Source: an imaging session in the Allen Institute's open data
# Flashed images hold down the upper interneurons of visual cortex

For an hour, a mouse watched eight familiar photographs flash on a screen. Many inhibitory neurons near the surface of its primary visual cortex gave a small response to each flash, and so appeared to be weakly excited by the task. Then the flashes stopped. Within about three seconds, with the mouse standing still before a blank screen, interneurons surged at every depth. The deeper ones soon settled back, but those near the surface stayed more active for minutes. The images had apparently been holding them down all along. About twenty cells lying deeper did the reverse. They had answered the flashes strongly, tiring little with repetition, and most of them now dropped away.

This session shows that division of labour within one small column of cortex. It also holds an unplanned experiment, because halfway through the hour the mouse stopped working while the images carried on.

## The circuit and the experiment

Cortical inhibition comes from several families of cells. Parvalbumin cells inhibit the cell bodies of excitatory neurons, and somatostatin cells inhibit their dendrites. VIP cells, common in upper layer 2/3, mainly inhibit somatostatin cells and are inhibited by them in return (Millman et al., 2020, eLife). Layer 1 has its own interneurons, most marked by the gene Ndnf, which inhibit the tips of dendrites. In auditory cortex, somatostatin cells tightly control their sensory responses (Abs et al., 2018, Neuron).

Here the calcium indicator jGCaMP8s was expressed across inhibitory neurons in a female mouse about four and a half months old. The families cannot be told apart in this recording, so every family name attached to a result below is a guess. Eight planes, each 400 µm wide, were imaged about 11 times a second. They gave 389 cells, leaving out duplicates and cells near the edges. I call the 196 cells at 26–158 µm "upper"; they lie roughly in layer 1 and the top of layer 2. The 193 "deep" cells, at 198–316 µm, lie roughly in the rest of layer 2/3. The boundary was drawn after seeing the data, and the two groups were imaged by separate beams.

Activity is given in points, one point being a fluorescence change of 1% of baseline (1% ΔF/F). A constant background signal weighs more in the upper planes, so points understate upper cells by roughly a third relative to deep ones.

The mouse was at a late stage of training on a change-detection task and was free to run on a disc. An image appeared for 250 ms every 750 ms, and licking when it changed earned water. No flashes were omitted. Grey screen came before and after the task, and ten showings of a 30-second film ended the session.

From minute 3 to minute 28 the mouse caught 61 of 95 changes and licked at about 10% of repeats. Afterwards it caught 2 of 173. Unless stated otherwise, flash responses come from this later period, when task movements no longer disturbed them.

## 1. Upper cells are more active without the flashes

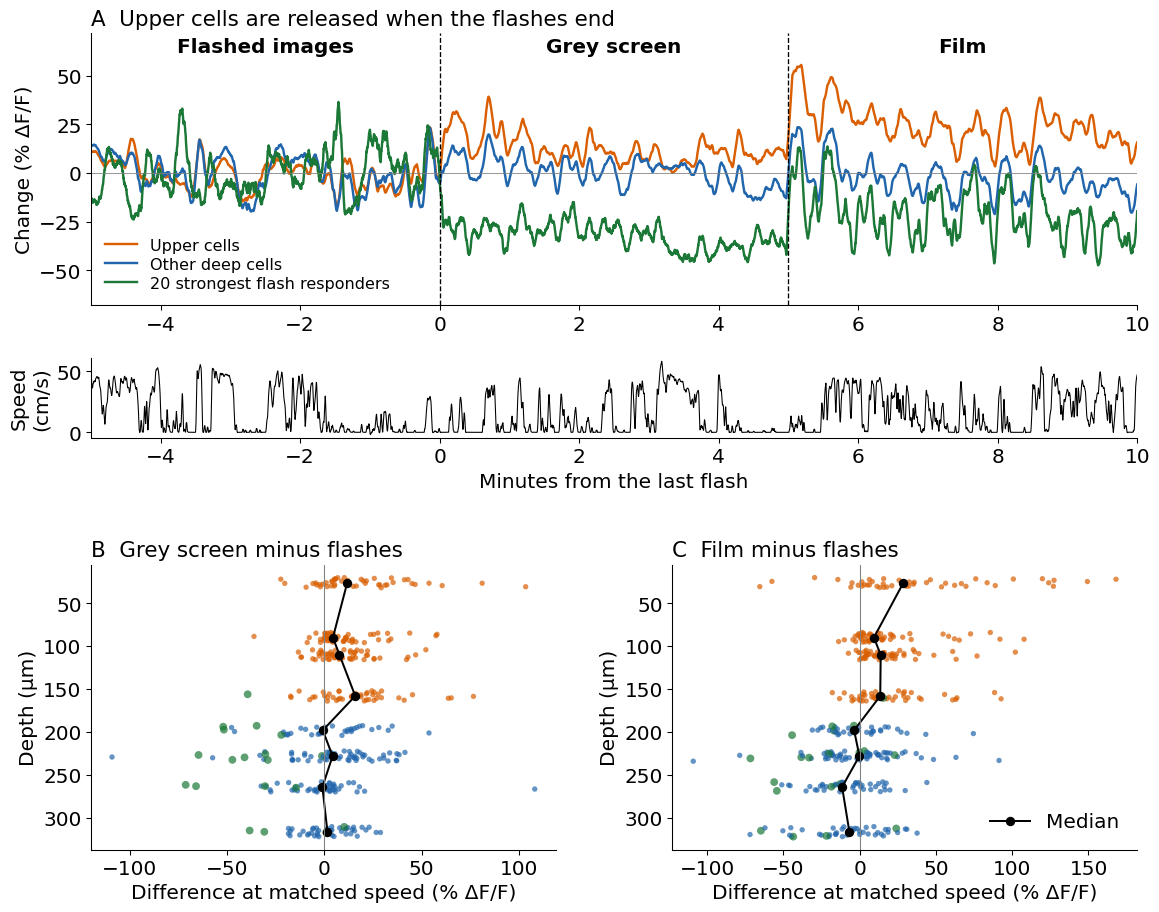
When grey screen replaced the flashes, the median upper cell gained 9.4 points, comparing five minutes on either side at matched running speed. The median deep cell gained 1.7 (panels A and B). Ninety upper cells rose by more than they had ever shifted between neighbouring five-minute stretches of the task, and only 8 fell by that much. Deep cells split evenly, with 43 rising and 37 falling.

The rise was not immediate. Upper cells began to climb nearly two seconds after the last flash and peaked at about 3.5 seconds, while the disc was motionless. This first surge was almost as large in deep cells (18 points against 20). What set upper cells apart was persistence. They gained 15 points over the first minute and kept 8 over the next four, while deep cells fell from 9 to 1.

The start of the task, an hour earlier, gave the mirror image. Upper cells lost a median of 5.9 points in the first minutes of flashes, most of all at 26 µm, and deep cells gained 0.8. The cells pushed down most at the start were those released most at the end (rank correlation −0.71). Steady drift of the focus could not easily produce two abrupt, opposite steps.

Arousal probably adds to the effect. The release of upper cells was 12 points while the mouse stood still but only 4 while it ran. Deep cells gained 7 points in stillness and lost 5 during running. A mouse surprised by the blank screen may have stayed more alert at rest, lifting all cells. In both states, however, upper cells gained more than deep ones.

The film also favoured upper cells (panel C). They stood a median of 14 points above their level during the flashes, a few points higher than on grey screen. Deep cells stood 6 points below theirs, though only after subtracting the glow of the surrounding fibres, the neuropil. At 26 µm the median gain was 29 points, and the six largest gains in the column, 120–168 points, all belonged to that plane. Most upper cells followed the film from one showing to the next, so they are well able to respond to visual input. Their gain during the film only weakly predicted their gain on grey screen (correlation about 0.3), perhaps because they include more than one cell type.

VIP cells in this task are known to be suppressed by familiar images and driven by novel ones (Garrett et al., 2020, eLife). Here a similar suppression reaches into layer 1, where most interneurons are not VIP cells. Familiarity itself was not tested. No new photographs were shown, the film also moves and has no gaps, and high contrast alone can suppress VIP cells (Millman et al., 2020).

## 2. Each flash recruits deep cells in two waves, while others dip and recover

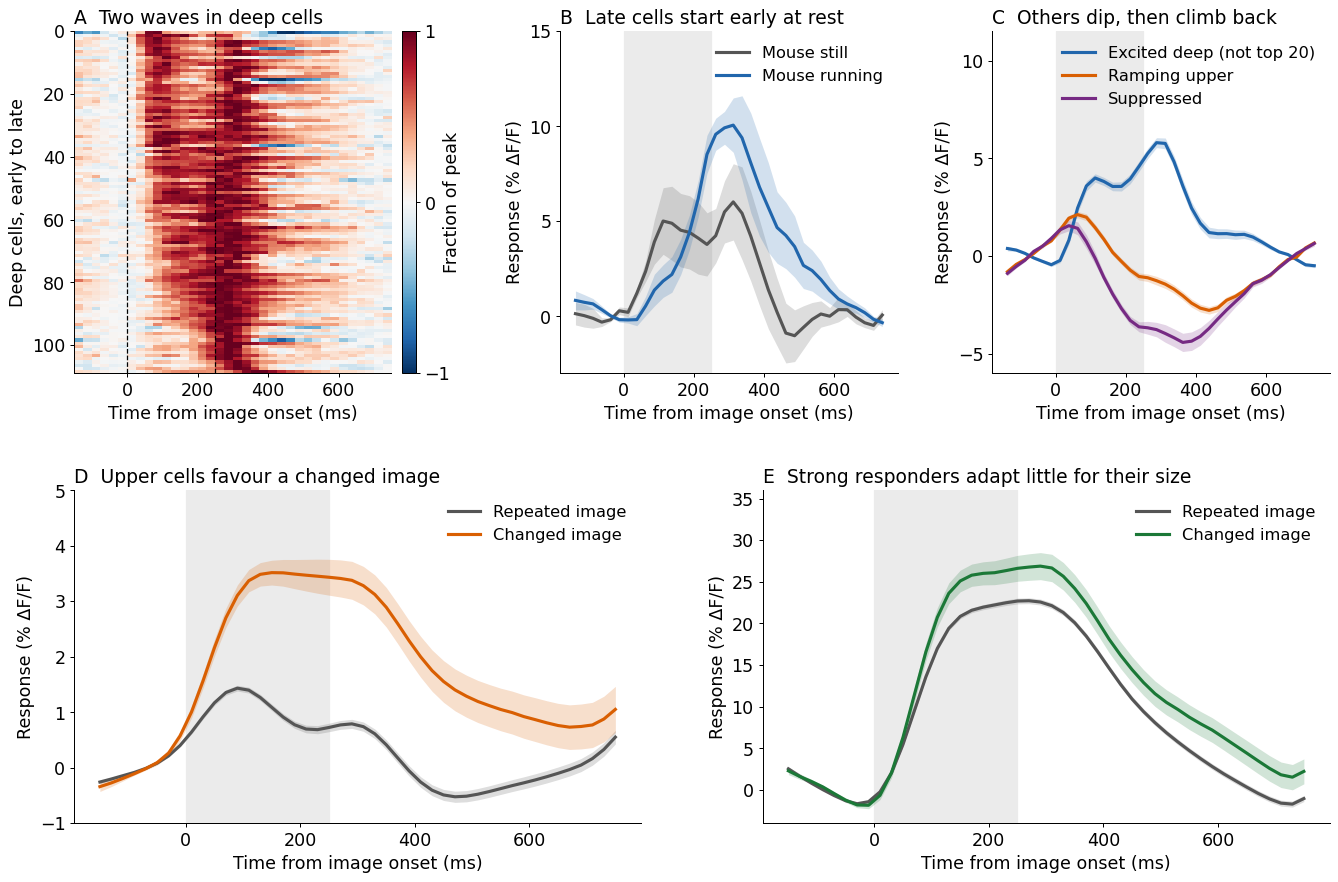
A repeated image excited 237 cells (61%) and suppressed 27 (7%). With randomly shifted flash times, at most one cell passed the same test. Deep cells carried most of the response: 71% were excited, against 51% of upper cells, and the median responses were 2.9 and 0.8 points. The upper figure is fragile. Fully subtracting the neuropil left 59% of deep cells excited but only 22% of upper ones.

Deep cells also carried more information about the picture. Responses differed among the eight images in 46% of deep and 19% of upper cells. A single held-out flash could be identified 56% of the time from deep cells and 35% from upper cells, where chance is 12.5%.

Deep activity came in two waves, peaking at about 110 ms and about 300 ms, just after the image vanished. The 109 most reliable deep cells reached half their peak at a median of about 80 ms. Two thirds did so within 100 ms, while a fifth took longer than 150 ms. The order held between separate halves of the trials (correlation 0.82; panel A is sorted on one half and shows the other).

That order depended on what the mouse was doing. The late cells took about 210 ms during running but only 75 ms at rest (panel B), whereas early cells took about 60 ms in both states. At rest all four deep planes peaked in the first wave; during running only the deepest did. Lateness is therefore not a fixed property of a cell. The first wave may reflect incoming visual input, and the second local excitation that builds more strongly during running.

Other cells ran in the opposite phase (panel C). Suppressed cells reached their low point about 340 ms after image onset. In all, 104 cells climbed during the grey gap towards the next flash, including 43% of those at 26 µm. This ramp was much the same whether the mouse was still (2.5 points), running (2.9) or, earlier, working for water (2.8).

Such ramps, known from VIP cells (Garrett et al., 2020), can look like anticipation, but these needed no interest in reward. Cells that ramped also tended to be released more than others when the flashes ended (correlation 0.45 across all cells). The simplest reading is that each flash delivers inhibition and the ramp is the beginning of recovery, cut short by the next flash. With no omitted flashes, the session cannot exclude a learned sense of timing.

## 3. Twenty strong responders keep most of their response with repetition

The twenty cells with the largest flash responses, the top of a continuous range, gave a median of 17 points, against 1.3 for all the rest. Nineteen were deep. Nineteen rose when the task began, and fifteen fell clearly when it ended; the group's median fall was 33 points.

For their size, these responses differed little between a new image and one just seen many times (panels D and E above). A change raised their mean response from 19 to 23 points, a factor of 1.2. In the other deep cells it raised the response from 2.5 to 5.7 points, and in upper cells from 1.0 to 3.4. A change thus added 2–4 points in every group, and the twenty stand out for how much survives repetition. Many of them were dim at rest, which inflates relative signals, but choosing the strongest cells by absolute brightening or by reliability still gave a factor of only 1.3. Choosing them by their response to changes gave 1.6.

The balance of inhibition therefore shifts with repetition. A changed image recruits interneurons throughout the column. By the very next flash the extra population response has gone, while the strong responders carry on.

My guess is that these are somatostatin cells and that they supply the inhibition that holds the upper cells down. They lie at a suitable depth and are active at the right times, although their fast rise, to half peak in about 75 ms, would also suit parvalbumin cells. The direct evidence is weak. With speed and image held constant, they fluctuated against the released upper cells (correlation −0.26), whereas other deep cells fluctuated with them (+0.64). Without neuropil correction the values were +0.20 and +0.70, so the contrast is robust but the negative sign is not. The strong responders' flash-evoked increments also failed to predict those of the upper cells (0.04). A shared input could be moving the two groups in opposite directions.

## 4. The change signal fades with time and does not predict the lick

Across all cells, a change added 4.1 points to the flash response while the mouse was working, and 2.8 points after it quit. Responses to repeated images hardly moved, from 2.9 to 2.6 points.

This looks like an effect of engagement, but the signal had been fading from the start. It exceeded 6 points in the first ten minutes, including the opening three, when the mouse was not yet catching changes. It was 3.8 in the ten minutes before quitting and 3.4 in the ten after. Once time and running speed were allowed for, engagement added nothing detectable (−0.3 ± 0.8 points). Slow habituation or waning arousal could explain the decline.

Within the working period, caught changes did not evoke more activity than missed ones. They added 3.7 points and missed changes added 4.9. That difference shrank to 0.5 ± 0.7 points once image identity, prior speed and prior activity were taken into account.

The inhibitory population therefore registered changes that the mouse ignored, and went on doing so for half an hour after it quit. This fits a largely automatic mechanism, in which a new image arrives through inputs that repetition has not yet weakened. Whatever caused the misses is not visible in the overall size of this response.

## 5. Movement lifts most cells, and stopping to drink lowers them

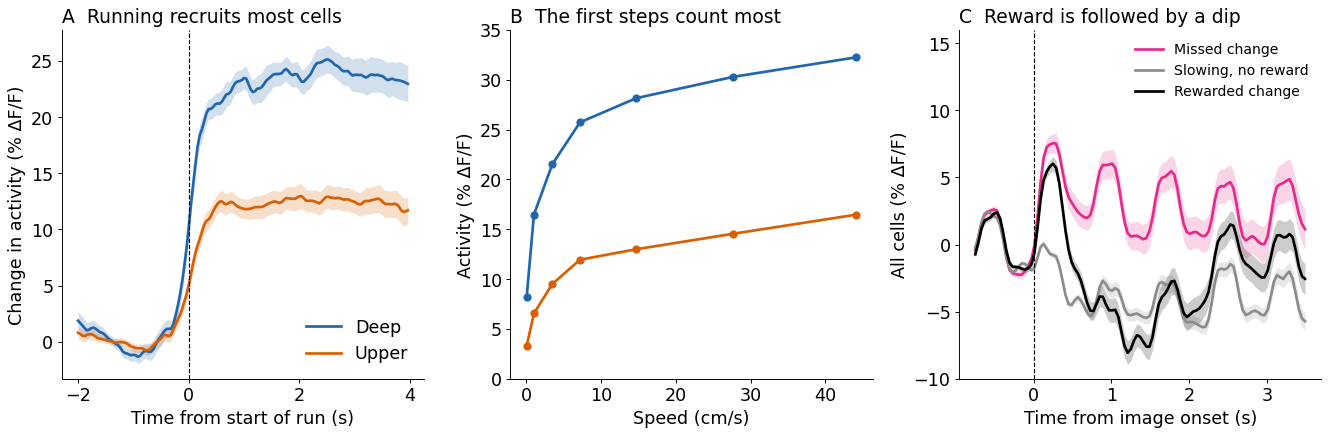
Across 45 starts from rest, 332 cells (85%) became more active and only two became less so. The median gain was 24 points in deep cells and 11 in upper cells (panel A), a gap that narrows to about 28 against 20 once the background signal is allowed for. In deep cells the gain is about eight times the median response to an image.

Most of the gain came with the first steps (panel B). Deep cells averaged 8 points at rest, 26 at 7 cm/s and only 32 at 44 cm/s. Both groups were halfway up within about 80 ms of the first movement of the disc, when speed itself took 200 ms. They seem to signal that the animal is active more than how fast it is going. Running is known to raise the activity of VIP, somatostatin and parvalbumin cells alike during visual stimulation (Pakan et al., 2016, eLife). A shared arousal or motor input is the likely cause.

Reward was followed by a fall (panel C). One to two seconds after a caught change, 184 cells (47%) were suppressed and three were excited, and the population fell by 5.5 points. This is surprising, because reward activates most VIP cells across the cortex during early learning of an auditory task (Szadai et al., 2022, eLife).

Stopping explains most of the dip. Similar slowdowns without licks or water lowered activity by 4.2 points, not reliably less than reward did. Cells that gained most from running lost most after reward (correlation −0.59). On the ten rewarded trials when the mouse was already nearly still, activity rose by about 5 points. But it also rose after equally still moments without reward, by 3 points after repeats and 8 after four missed changes, so no signal specific to reward emerges.

## 6. Two cells break the pattern

Five layer 1 cells gave more than 10 points to a changed image and less than a third as much to a repeat. One of them was also among the two cells that running suppressed, by 12 points. It gave 2.4 points to a repeated image and 17 to a changed one, ranging from 9 to 30 with the picture. Its response was the same on caught changes (16.3 points) as on those ignored after quitting (16.5), and it gained 44 points during the film. It may receive strongly adapting visual input together with inhibition from its movement-driven neighbours. It shows that sensitivity to change need not come with excitation by movement.

One of the strong responders, at 198 µm, preferred the disappearance of the image. It held about 21 points during the flash, then jumped to 51 points some 110 ms after the screen went grey. Its jump at image offset was three times that of any other cell. Input from neurons that respond to offsets, or a rebound from inhibition, could explain it. Either way, it is most active early in the gap, when most of its deep neighbours are winding down.

## 7. An apparent decision signal is mostly movement of the brain

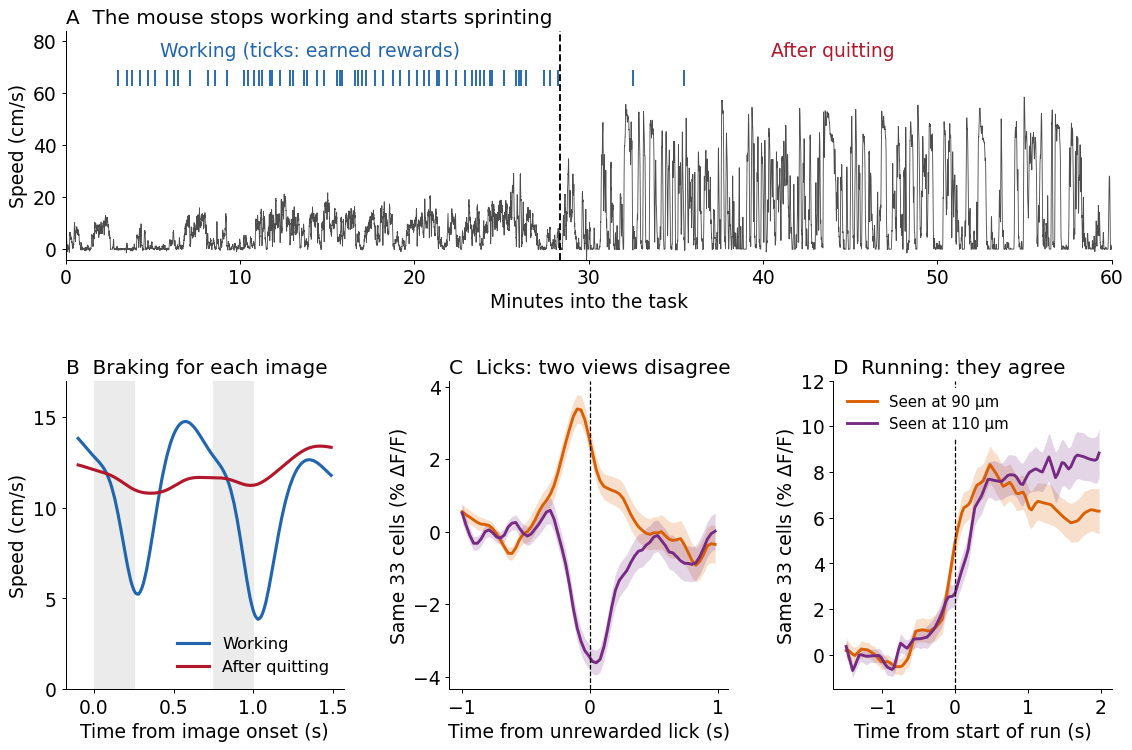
While working, the mouse ran in time with the images. When it was running and did not lick, its speed swung from about 15 cm/s in the gap to 5 cm/s at 280 ms after image onset, as though it were preparing to lick each time. After it quit, the swing shrank to about 1 cm/s at comparable speeds, and it began to sprint in bouts (panels A and B).

When the mouse did lick at a repeated image, 77 cells brightened and 87 dimmed. The same pattern separated caught from missed changes. It looked like two opposing sets of interneurons announcing a decision.

Thirty-three cells that appeared in both the 90 and 110 µm planes argue otherwise. Around a lick, 24 of them brightened in the upper view while dimming in the lower one (panel C). A cell cannot fire more and less at once, so the tissue must have shifted vertically as the mouse braked and reached for the spout. A real lick signal could lie underneath, but it cannot be separated here. The effect nearly cancels in the average over cells.

The main findings pass the same test. The two views agreed in sign for 31 of the 33 cells at the start of a run (panel D), 31 at the end of the flashes, 32 during the film and 28 for image changes. For the small ramps agreement was weaker, at 22.

One further effect remains unresolved. After the mouse quit, deep cells sat a median of 6.7 points higher at matched speed, while upper cells sat 1.1 lower. Disengagement may strengthen inhibition in layer 2/3. However, the rise began minutes before the mouse quit, and the tissue was drifting over the same period.

## What the session suggests

In this one mouse, two influences shaped inhibition in the upper cortex. Movement raised nearly all interneurons together. What was on the screen set the balance among them: repeated flashes favoured a small deep group, whereas grey screen and film favoured the cells near the surface, and a changed image briefly recruited those surface cells too.

If the deep group proves to be somatostatin cells, repeated images would put them in charge of inhibiting excitatory dendrites. When the flashes end, more of that control would pass to layer 1 cells, while VIP cells would be freer to restrain the somatostatin cells. Molecular identity is known to predict how such interneurons follow brain state (Bugeon et al., 2022, Nature). Identifying these twenty cells, and then silencing them during the flashes, would test the idea.

